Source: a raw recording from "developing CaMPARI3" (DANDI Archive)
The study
CaMPARI is a fluorescent calcium sensor that violet light converts permanently from green to red while calcium is high. Its fluorescence also dims reversibly on binding calcium, the opposite sign to GCaMP. To develop CaMPARI3, CaMPARI1 and candidate variants were expressed in mice with viral vectors and compared by two-photon imaging of the living visual cortex.

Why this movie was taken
It is one of many recordings comparing variants. Living mouse phpV10-4 expresses CaMPARI1 variant 10 after retro-orbital injection of a PHP.N-capsid virus; visual cortex, 120 µm deep by the recording's name, 950 nm, during visual stimulation (type and timing not stored). Left: fluorescence, darker when calcium rises. Right: same area, fall below each pixel's 85th percentile in the clip, in noise units (1 black, 10 white), so a calcium rise lights up. 150 frames, 0.4 s apart, 0 to 59.6 s, each averaging 12 raw frames; smoothed in space and time. Crop of 172x172 from 512x512 px, enlarged 2-fold; crop and excerpt were placed using the authors' traces, so not a random sample. Scale not recorded; no motion or bleaching correction. Flickering mottle on the right is noise; movement, bleaching, stray light or vessel shadows can also show.

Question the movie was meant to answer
Does the sensor's fluorescence change during visual stimulation, and if so where and when?

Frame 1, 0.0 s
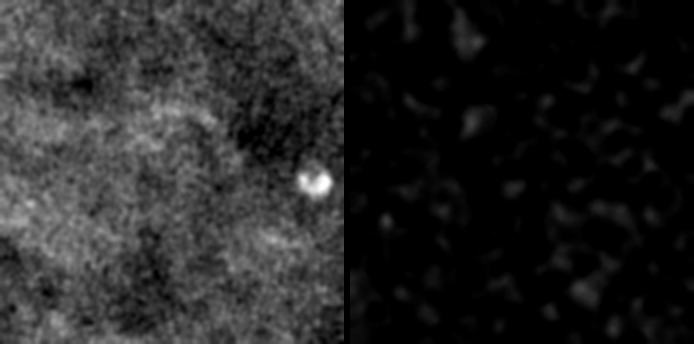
The tissue is superficial visual cortex, probably layer 2/3 at 120 µm, where neuronal cell bodies sit in a dense felt of dendrites and axons, the neuropil. When visual input drives these neurons to spike, voltage-gated channels admit calcium, which pumps and buffers clear over roughly a second. CaMPARI's calmodulin binds that calcium and the green form dims, so an active cell should darken and then recover. Permanent conversion also needs violet light, and none is mentioned here, so the experiment tests this reversible dimming in variant 10.

One cell body stands out, carrying far more sensor than its surroundings. Its signal forms a crescent around a darker, off-centre notch, as expected if the sensor fills the cytoplasm but is kept out of the nucleus; CaMPARI is known to carry a nuclear export signal. It is probably a neuron, though nothing here proves its type. The rest is dim, uneven neuropil, whose darker patches may be vessel shadows or weakly expressing cells.

The system looks close to rest: the bright cell produces no distinct fall in fluorescence, and the faint patches scattered over the neuropil are no stronger than noise would give. Brightness alone cannot reveal resting calcium, because expression level also sets it.

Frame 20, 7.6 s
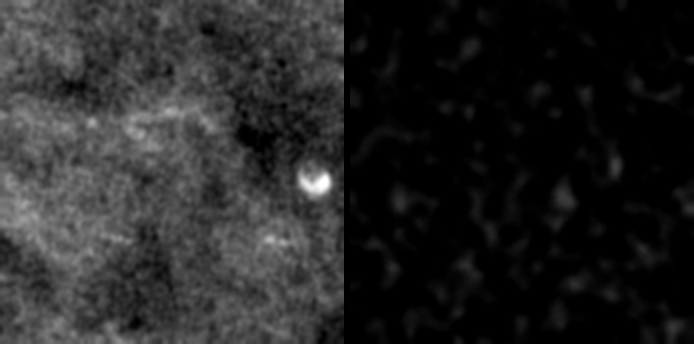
The cortex as a whole dims slightly twice, but no single cell or patch of neuropil stands out. Faint falls spread through the neuropil at about 1.2 to 2.4 s, almost vanish from 3.2 to 6.0 s and return from 6.8 s; each time mean fluorescence drops by roughly 1%. Shared synaptic drive that admits calcium into many axons and dendrites could do this, and so could a small change in blood absorption, focus or brightness. The individual patches change place from one moment to the next, so they mark no fixed set of processes.

The sensor-rich cell keeps its bright crescent and as a whole varies by only about 1%. A burst of spikes should dim the whole cell body for a second or more, unless it is too small for this variant to report.

By 7.6 s the cell's nuclear notch looks more open and a few thin fragments and spots sharpen in the neuropil, probably dendrites or axons. A small shift in depth, as breathing or a movement of the animal can cause, fits better than calcium, because some structures brighten while the cell's upper rim weakens.

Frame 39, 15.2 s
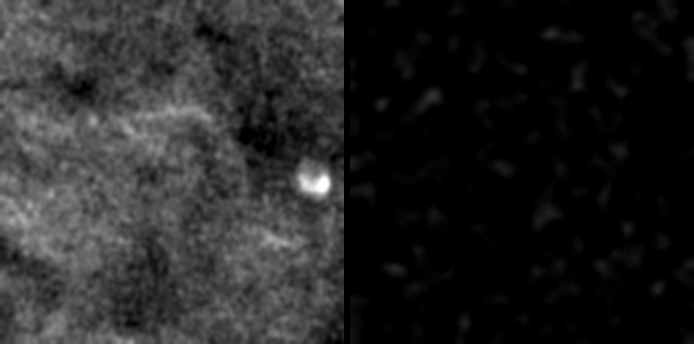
The neuropil's faint fall reaches its low at about 8.0 s, clears by about 10 s, and is followed by a weaker, briefer one near 13.2 s. Mean fluorescence is about 1% lower at 8.0 s than at 11.6 s, so a broad stretch of tissue did dim together. A volley shared by many axons and dendrites could cause this, but so could blood absorption or a slight loss of focus, and no patch persists in one place. The sensor-rich cell's cytoplasm changes by no more than 1 to 2% and shows no burst. Single spikes could still pass unseen if variant 10 dims only slightly for each one.

A bent, thin neurite, a dendrite or axon, now shows more of its course: its descending limb toward the bright cell is clearer at 8.8, 10.0 and 14.0 s and fainter between, though no junction with the cell is visible. By 15.2 s the cell's upper rim has filled in again and its nuclear notch is shallower. These reversible changes support the earlier reading that the tissue is shifting slightly through the focal plane.

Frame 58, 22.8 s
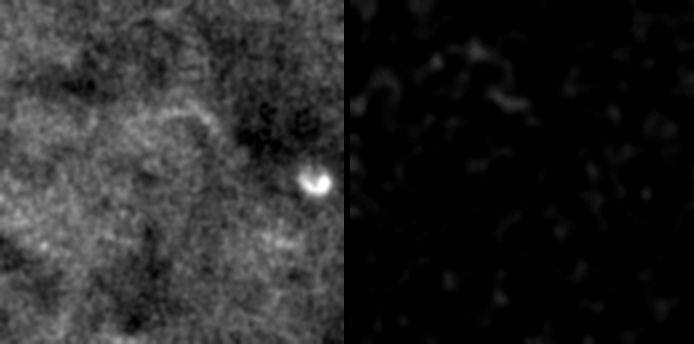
The neuropil goes through another faint, widespread fall. It begins at about 15.6 s, holds from 16.4 to 19.6 s and eases by about 22 s, lowering mean fluorescence by about 0.8%, much like the falls near 2 and 8 s. Shared synaptic drive could dim many axons and dendrites this way, yet so could more blood in the light path or a focus shift, and the falls stay patchy and near noise level.

One small patch above the neurite's arch is more persistent, recurring in nearly the same place from about 18.4 to 22.8 s, unlike the wandering falls. It could be local activity in processes or a dim cell, but no soma outline is visible there. By 22.8 s another fall runs along the neurite's upper edge as its arch sharpens, and the sensor-rich cell's nuclear notch reopens, so tissue movement remains at least as likely.

That cell dims by no more than 1 to 2% and is brightest at about 22.4 s, so it shows no resolvable burst.

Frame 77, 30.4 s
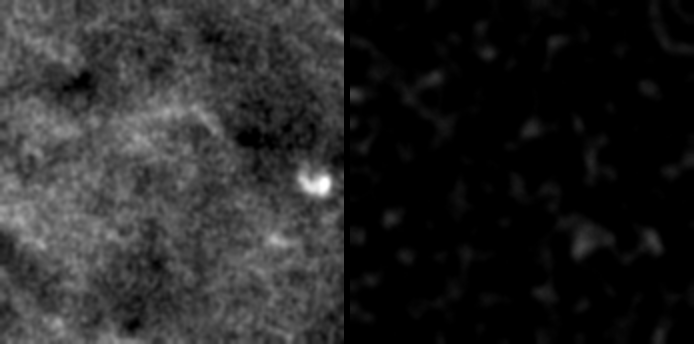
The neuropil dims again, slightly more than before: faint patches multiply from 23.6 s, are most extensive at about 25.2 to 26.4 s, and have largely cleared by 27.6 s, as mean fluorescence falls about 1% and recovers within little more than a second. A volley of shared input could produce this. The patches keep rearranging, however, so blood absorption or a focus shift explains it as well.

The patch above the neurite's arch deepens to its strongest at about 24.0 to 24.8 s, some 4% below its usual level, then fades by about 26 s. Some seven seconds in one place is less like random noise, but slow for a brief burst; sustained local activity or drift remains possible.

The sensor-rich cell dims on all sides at about 26.8 to 27.2 s, by nearly 3%, while the neuropil is already recovering, and is back by 28.0 s. Calcium should dim all its cytoplasm in this way, but cell-sized patches of neuropil fluctuate nearly as much, so this is a weak candidate rather than a resolvable burst. By 30.4 s the neurite's far limb fades and the cell's upper rim opens again, which favours movement for those changes.

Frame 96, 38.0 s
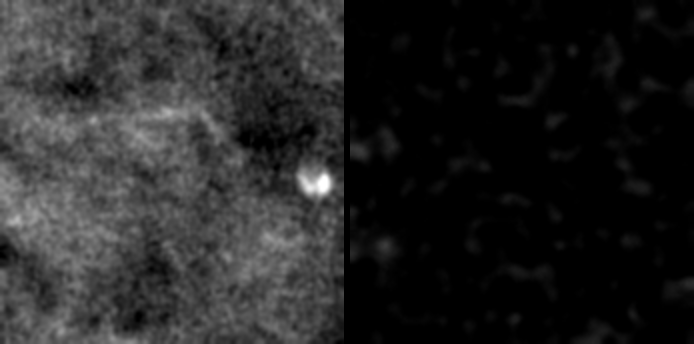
The neuropil shows another faint, widespread fall, at about 31.2 to 34.8 s, with a partial recovery near 33.2 s and a return by 35.6 s. This fall and the two before it began near 15, 23 and 31 s, about 8 s apart. Repeated visual drive could produce that rhythm. Slow changes in vessel diameter, which alter how much light blood absorbs, or tissue movement could do the same. The patches again rearrange rather than mark a fixed set of processes.

The sensor-rich cell dims by about 2.5% at 36.4 to 37.2 s, most on one flank and along its lower edge, though the neuropil is by then back at its high level. It recovers by 38.0 s. The dip is little larger than cell-sized patches of neuropil show by chance, so no burst is resolvable. Its upper rim, weak at 32 s, is fuller from about 34 to 36.8 s, and then the nuclear notch reopens. At the same time the neurite's far limb sharpens and the fragment below the cell fades into haze. One structure gaining while another fades fits a depth shift better than calcium. The falls beside that fragment at 30.4 s do not persist either.

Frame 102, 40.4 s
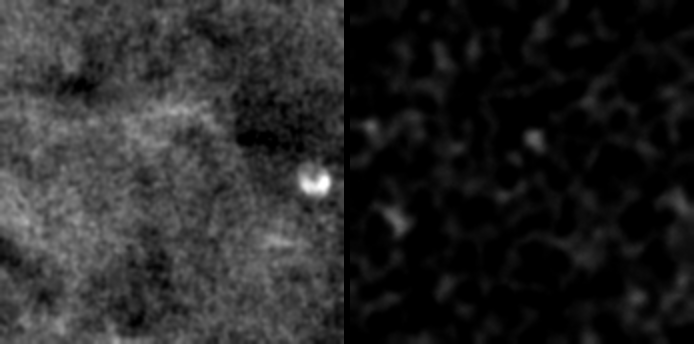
The neuropil enters another faint, widespread fall, and it arrives on time: the last one began near 31 s and this one near 39 s, again about 8 s apart. The tissue is nearly quiet until 38.8 s, then falls build from 39.2 s and spread through most of it by 40.4 s. This strengthens the case for a real slow rhythm over chance noise. Repeated visual drive could set it, by admitting calcium into many axons and dendrites together, but slow vessel or tissue motion could too.

Two compact falls stand out by 40.4 s. The stronger lies just beneath the neurite's arch, about half as wide as the bright cell, and has deepened since about 39.6 s to some 5% below its usual level. The other is in the neuropil far from the cell. Neither has a soma outline. The rapid onset of the first could be calcium entering local processes, but random patches rise almost as strongly. Meanwhile the neurite's descending limb blurs and the fragment below the cell sharpens, so a depth shift accompanies this episode.

The sensor-rich cell keeps its bright crescent and open nuclear notch, with no dimming beyond that of the surrounding tissue.

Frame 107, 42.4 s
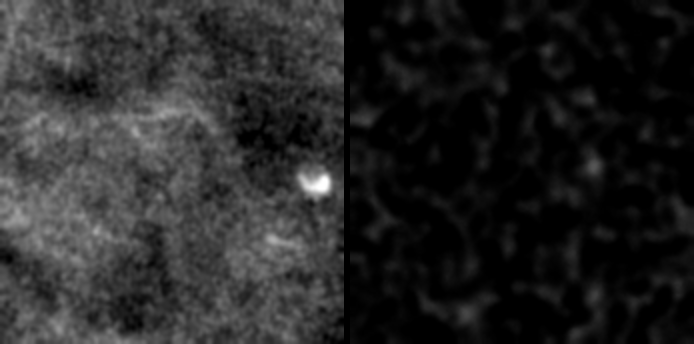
The neuropil stays dim throughout these two seconds, lowest at about 41.2 to 41.6 s, when faint falls cover most of the tissue. Shared input holding calcium up in many axons and dendrites could do this, and so could blood volume or focus.

The compact fall beneath the neurite's arch gives the most transient-like local time course: strongest at 40.4 s, it fades by about 42 s. A quick rise and slower clearance over one to two seconds is what a brief calcium influx into local processes could produce. A broader patch, about as wide as the sensor-rich cell body and next to the bright fragment below it, shows a fall at 40.8 to 41.2 s that then breaks into strands. Measured against the surrounding tissue it dims by only about 2%, as many patches do by chance, and it has no soma outline.

The neighbouring fragment sharpens over the same two seconds and the neurite's descending limb returns by 41.2 to 41.6 s, so a depth shift may also explain both patches.

The sensor-rich cell's upper rim thins, but its cytoplasm as a whole dims no more than the tissue around it, so there is no resolvable burst.

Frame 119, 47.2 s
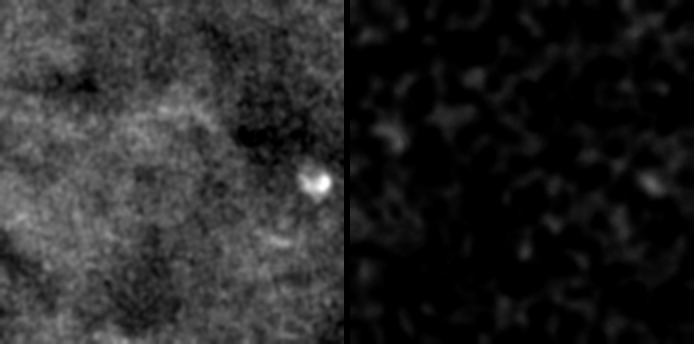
The neuropil returns to near quiet between its faint falls: those still widespread at 43.2 s have mostly cleared by 44.0 s, stay sparse through 46.4 s, and spread again from 46.8 s. The new fall begins about 8 s after the last, on the same schedule. One patch in the neuropil far from the sensor-rich cell recurs from 44.8 to 46.4 s, then fades. Local activity in processes is possible, but its changing shape and near-noise strength make this uncertain.

The sensor-rich cell dims as a whole at 46.8 to 47.2 s, by nearly 4%, while the neuropil has lost only about 1%. The flank away from its brightest lobe drops most, but the upper rim and the lower cytoplasm fall as well; the lobe loses less, although its brightest part is clipped at the top of the display, which hides change. Calcium from a burst should reach the whole cytoplasm, so this is the clearest candidate in that cell so far. Against it, the cell's outline changes at the same moment: its upper part turns hazy and a small spur appears at its lower edge, as a depth shift would produce. Cell-sized patches of neuropil can also dip by 2 to 3% by chance, so a burst is not resolvable.

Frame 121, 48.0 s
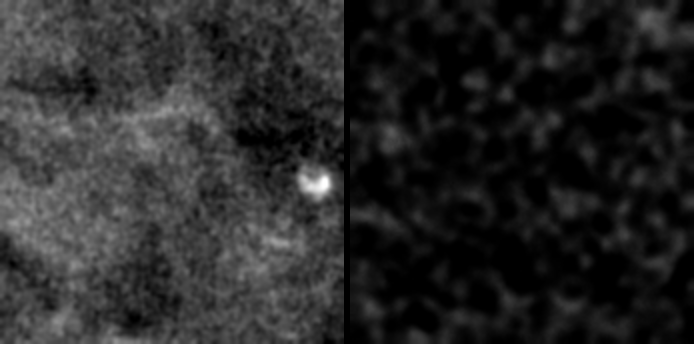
The neuropil goes deeper into its faint, widespread fall. Scattered patches at 47.2 s multiply through 47.6 s and cover most of the tissue by 48.0 s, when the tissue is already dimmer than in any earlier fall. The return on an 8 s schedule makes chance noise unlikely and suits repeated visual input loading many axons and dendrites with calcium. Blood could also set it: arterioles oscillate spontaneously at roughly 0.1 Hz (PMC11023696), and gratings dim even a calcium-insensitive fluorophore in superficial visual cortex, apparently through blood absorption (PMC12119086). Individual patches remain near noise level.

The sensor-rich cell begins to recover: its flank brightens by 48.0 s as that limb of the crescent fills in and the nuclear notch opens, but the cell as a whole is still about 3% low, compared with nearly 2% for the neuropil. A calcium rise that is clearing would look like this, and so would a cell returning toward focus while the whole tissue dims. The neurite's descending limb fades while the rest of its arch narrows to a sharper line, so movement remains a sufficient explanation for the cell's extra change.

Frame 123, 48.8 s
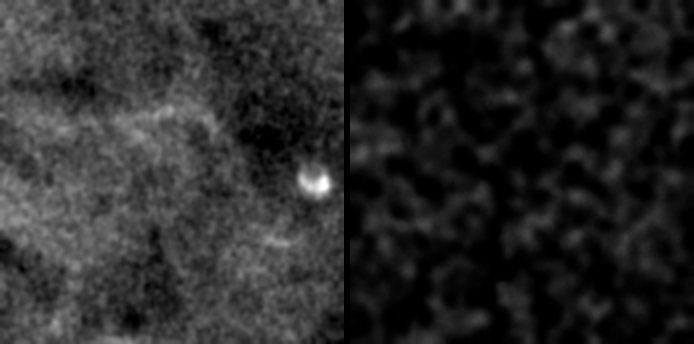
The neuropil reaches the deepest point of this fall at about 48.8 s, when mean fluorescence is some 2% below its level at 44 to 46 s, the largest drop so far. The fall now covers nearly the whole tissue. About two seconds of sustained dimming is long enough for shared synaptic input to hold calcium up in many axons and dendrites. Individual patches still change shape between moments, and none intensifies into a local transient. A tissue-wide dimming from blood volume or focus would push scattered noise past threshold in the same way, so the cause stays open.

The sensor-rich cell remains dimmed on every side by about 3%, only slightly more than the neuropil, as its upper rim fades and its nuclear notch widens into a smooth bowl. Its lower cytoplasm looks bright but has in fact dropped too. Most of this is the tissue-wide fall, so it cannot be assigned to spikes in this cell. The neurite's descending limb begins to reappear by 48.4 s and is clearer at 48.8 s. One structure gaining as the cell's rim weakens again fits a small depth shift, now coinciding with the neuropil fall.

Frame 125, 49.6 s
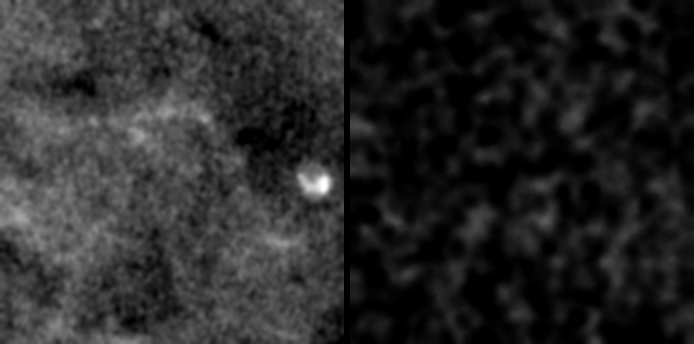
The neuropil holds the bottom of its fall at 49.2 s and only starts to recover by 49.6 s, with no local transient emerging. If shared input were loading axons and dendrites with calcium, this could be the start of clearance, but blood volume or focus could relax as slowly.

One compact patch, just outside the neurite's bend, becomes better defined from 48.8 to 49.6 s. Calcium in that process could produce it. However, the start of the descending limb weakens there while a spot beneath the arch sharpens, so the neurite slipping out of focus is at least as likely. Another weak patch, in the neuropil between the neurite and the fragment, holds its place but does not strengthen.

The sensor-rich cell dips a second time, to about 4% below its usual high level, again on all sides and most on the flank away from its brightest lobe. The surrounding tissue is down 2%, so the cell's own share is only about 2%, no more than cell-sized patches of neuropil show by chance. A weak calcium rise and a slight loss of focus both remain possible, and no burst is resolvable.

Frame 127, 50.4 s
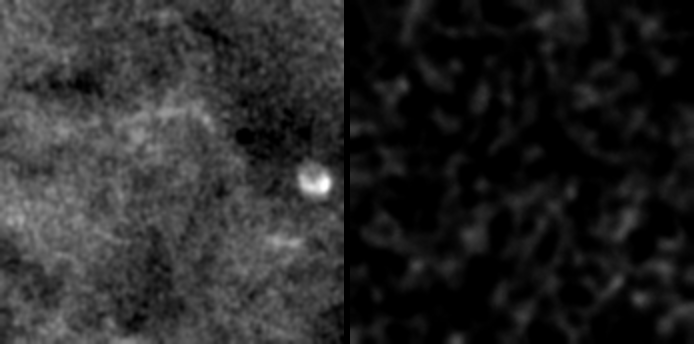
The neuropil begins to recover, but is not yet quiet: patches thin through 50.0 and 50.4 s, first around the neurite, yet still cover more tissue than at the height of the earlier falls. Mean fluorescence has regained only about a third of what it lost. Calcium clearing from many axons and dendrites after shared input could recover this way, but so could relaxing blood volume or a return of focus.

The compact patch outside the neurite's bend weakens at 50.0 s and is gone by 50.4 s, so it was not sustained local activity. A narrow fall instead sharpens between the sensor-rich cell and the fragment below it at 50.0 s and shortens by 50.4 s. Its elongated form could fit calcium in a single process, but the neighbouring fragment straightens as it appears, so movement may explain it.

The sensor-rich cell recovers in step with the tissue, from about 4% to less than 3% below its high level. Its upper rim fills in and its nuclear notch becomes shallower, while the spot beneath the neurite's arch fades, again suggesting a depth shift. No burst is resolvable.

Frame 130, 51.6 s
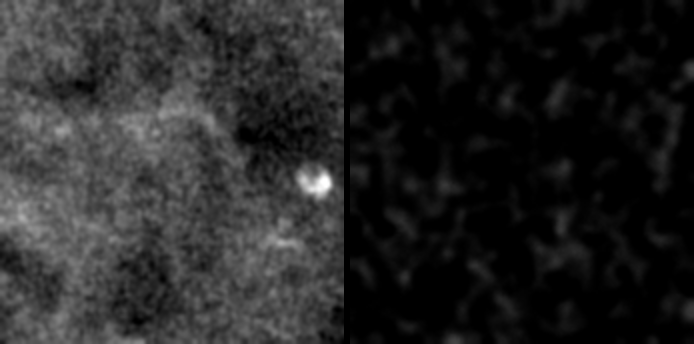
The neuropil settles back toward quiet, with patches fading markedly by 51.6 s, though its mean fluorescence remains below the level before the fall. The fall that began near 46.8 s has thus lasted some four to five seconds, about half of the 8 s cycle. A stimulus shown for half of each cycle could impose that timing on calcium, or on blood volume through the vessels' response to activity; the time course alone does not separate them. A short weak strand between the neurite and the fragment holds its place from 50.8 to 51.6 s without strengthening, too little to call local activity.

The narrow fall between the sensor-rich cell and the fragment dissolves by 51.2 s, and a small spot then brightens in nearly the same place. A process clearing calcium could recover this way, but the fragment thins and curves at the same time, so a structure returning to focus is at least as likely.

The cell regains most of its brightness together with the tissue. Its upper rim thins and its nuclear notch reopens by 51.6 s, as a faint fall extends from the neuropil above into the cell, while the neurite's descending limb sharpens. These changes again favour movement over a burst.

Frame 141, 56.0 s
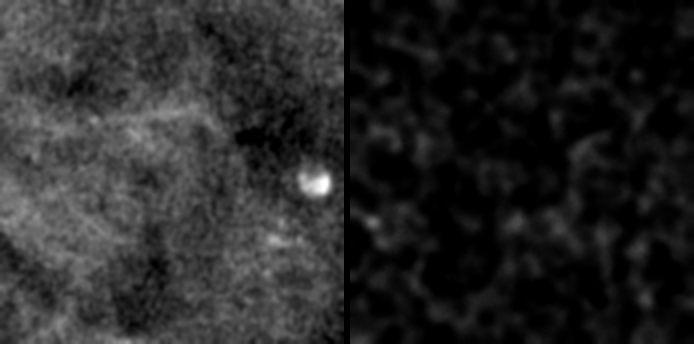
The neuropil passes through its quietest phase at about 52.0 to 52.8 s, stays nearly level until 54.8 s, and then enters another faint, widespread fall. Patches multiply from about 55.2 s and cover most of the tissue by 56.0 s. The onset comes 8 s after that of the last fall. Another return on schedule makes a real, externally timed rhythm likely, because spontaneous vessel oscillations are rarely so regular, but it does not tell calcium from a blood-flow response to the same stimulus.

Before that spread, a compact fall appears in the neuropil far from the sensor-rich cell at 53.2 to 53.6 s and breaks up by 54.4 s. That brief course could fit calcium in local processes, but it is weak and has no soma outline.

By 56.0 s a curved fall lies along the neurite's descending limb as that limb fades, while its arch stays a sharp line and the fragment below the cell shrinks to a spot. The process slipping out of focus explains this at least as well as calcium. The sensor-rich cell is about 2% dimmer than its high level, little more than the neuropil, so no burst is resolvable.

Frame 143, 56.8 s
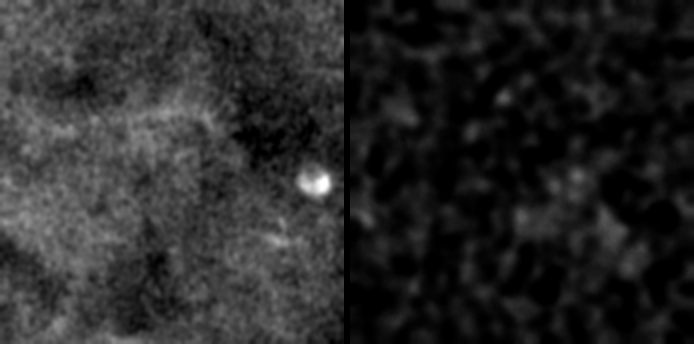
The neuropil reaches the bottom of this fall at about 56.8 s and the falls become more clustered. Two spots between the neurite and the fragment at 56.0 s merge by 56.4 s into a broader patch that persists at 56.8 s, and a second, wedge-shaped patch fills in beside the fragment. Neighbouring axons and dendrites sharing input could take up calcium together in this way. Measured against the surrounding tissue, however, these places dim by only 2 to 3%, as many patches do by chance, and neither has a soma outline.

The fall along the neurite's descending limb extends downward as a beaded strand at 56.4 s, then breaks into separate spots by 56.8 s. Calcium in one process could follow that course, but the limb is now barely visible while the fragment regains its curved shape, so a depth shift remains at least as likely.

The sensor-rich cell's upper rim fills in around a shallower nuclear notch. As a whole it is about 2% below its high level, just as the surrounding tissue is, hence no resolvable burst of its own.

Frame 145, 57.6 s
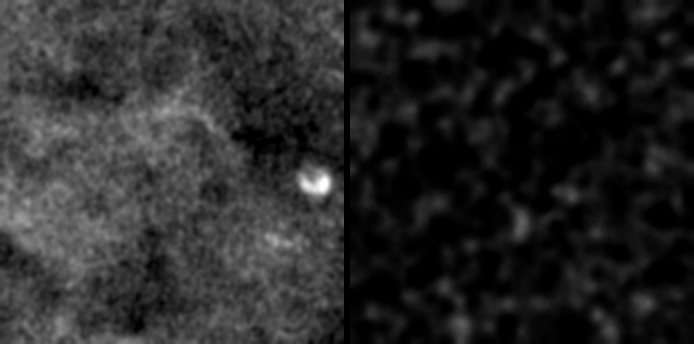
The neuropil's fall starts to ease, and its two clustered patches do not develop into a lasting local signal. The wedge beside the fragment narrows to a curved strand at 57.2 s and is almost gone by 57.6 s, while the broader patch breaks up. Axons and dendrites clearing calcium after a brief shared input could recover within this second, but both patches stayed weak, and noise prolonged by smoothing could fade the same way.

Only one edge of the broad patch persists, tightening into a short strip that holds its place through 57.6 s. Activity in a single process is possible, though no matching neurite is visible there.

Over the same interval the neurite's descending limb returns as its far limb fades, the fragment blurs into spots, and the sensor-rich cell's nuclear notch reopens. These opposing changes again favour a depth shift. The cell as a whole stays about 2% low, like the tissue around it, with no resolvable burst.

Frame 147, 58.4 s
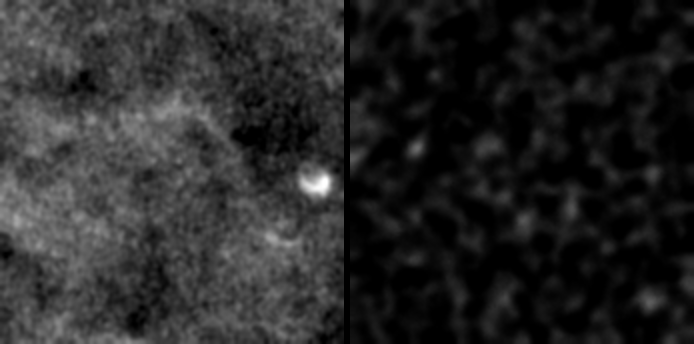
The neuropil's recovery stalls: mean fluorescence rises slightly to 58.0 s and then slips again at 58.4 s, so the tissue stays nearly as dim as at the bottom of this fall, with weaker patches giving way to a fine, faint mesh. Sustained input holding calcium up in many axons and dendrites could do this, as could blood volume or focus.

The short strip that outlasted the broad patch weakens and shrinks to a spot by 58.4 s, so it was not sustained activity in a single process. A compact fall appears beneath the neurite's far limb at 58.0 s and strengthens by 58.4 s, while another, beyond the fragment, holds its place throughout. Local calcium entry is possible, but neither has a soma outline and both remain weak.

The fragment sharpens from spots into a thin curve as the neurite's arch softens and the sensor-rich cell's upper rim fades, leaving an open bowl. This again suggests a depth shift. The cell's lower cytoplasm dims no more than the tissue does, with no resolvable burst.

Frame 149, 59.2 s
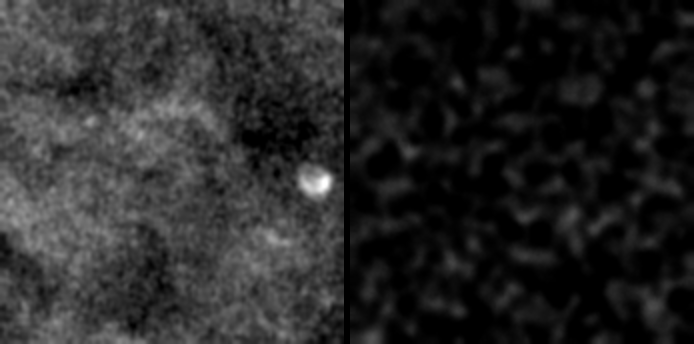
The neuropil touches a second low at 58.8 s and begins to recover by 59.2 s, with no local calcium signal emerging. About four seconds have passed since this fall began, as in earlier ones. The compact fall beneath the neurite's far limb weakens by 58.8 s and is almost gone by 59.2 s, while the one beyond the fragment spreads and fades. Two spots between the neurite and the fragment hold their places through 58.8 s, then loosen into strands. Small processes clearing calcium could recover this fast, but smoothed noise could too.

The sensor-rich cell dims as a whole by 59.2 s, to nearly 4% below its high level, with upper rim, flanks and lower cytoplasm all low, while the surrounding tissue is about 1.6% down. Calcium should dim all of these together, as here. A small move away from best focus could also do so, and the neurite's descending limb and the fragment's curve fade at the same time. The extra 2% is within what cell-sized patches of neuropil show by chance.

As the clip nears its end, this cell has dimmed weakly several times without a resolvable burst.

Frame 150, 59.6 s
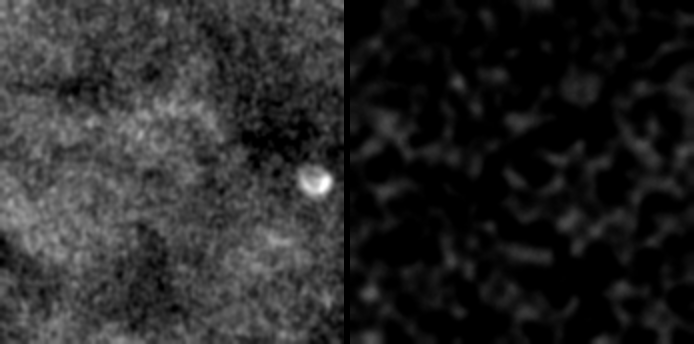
The cortex ends the clip recovering from its last widespread fall: mean fluorescence rises at 59.2 and 59.6 s and the faint patches thin, with no local calcium signal emerging. One spot between the neurite and the fragment stays in place, as does a short strip to the side of the fragment, but neither strengthens, so sustained activity in a process is only a guess.

The sensor-rich cell begins to brighten again but is still about 3% low on all sides, with the weak fall most visible as a thin arc across its middle, where the nuclear notch is clearer by 59.6 s. CaMPARI is probably largely excluded from the nucleus, so the arc suits a slight shift in focus better than calcium entry.

Over the whole minute, this cell dimmed as a whole by 3 to 4% at a few moments, none large enough to call a burst. The tissue-wide falls, recurring about every 8 s since the start, remain the best candidate response; the next was due after the clip ended. Their regularity suggests a visual stimulus, but they cannot be assigned to calcium rather than to the blood flow that such a stimulus also changes.

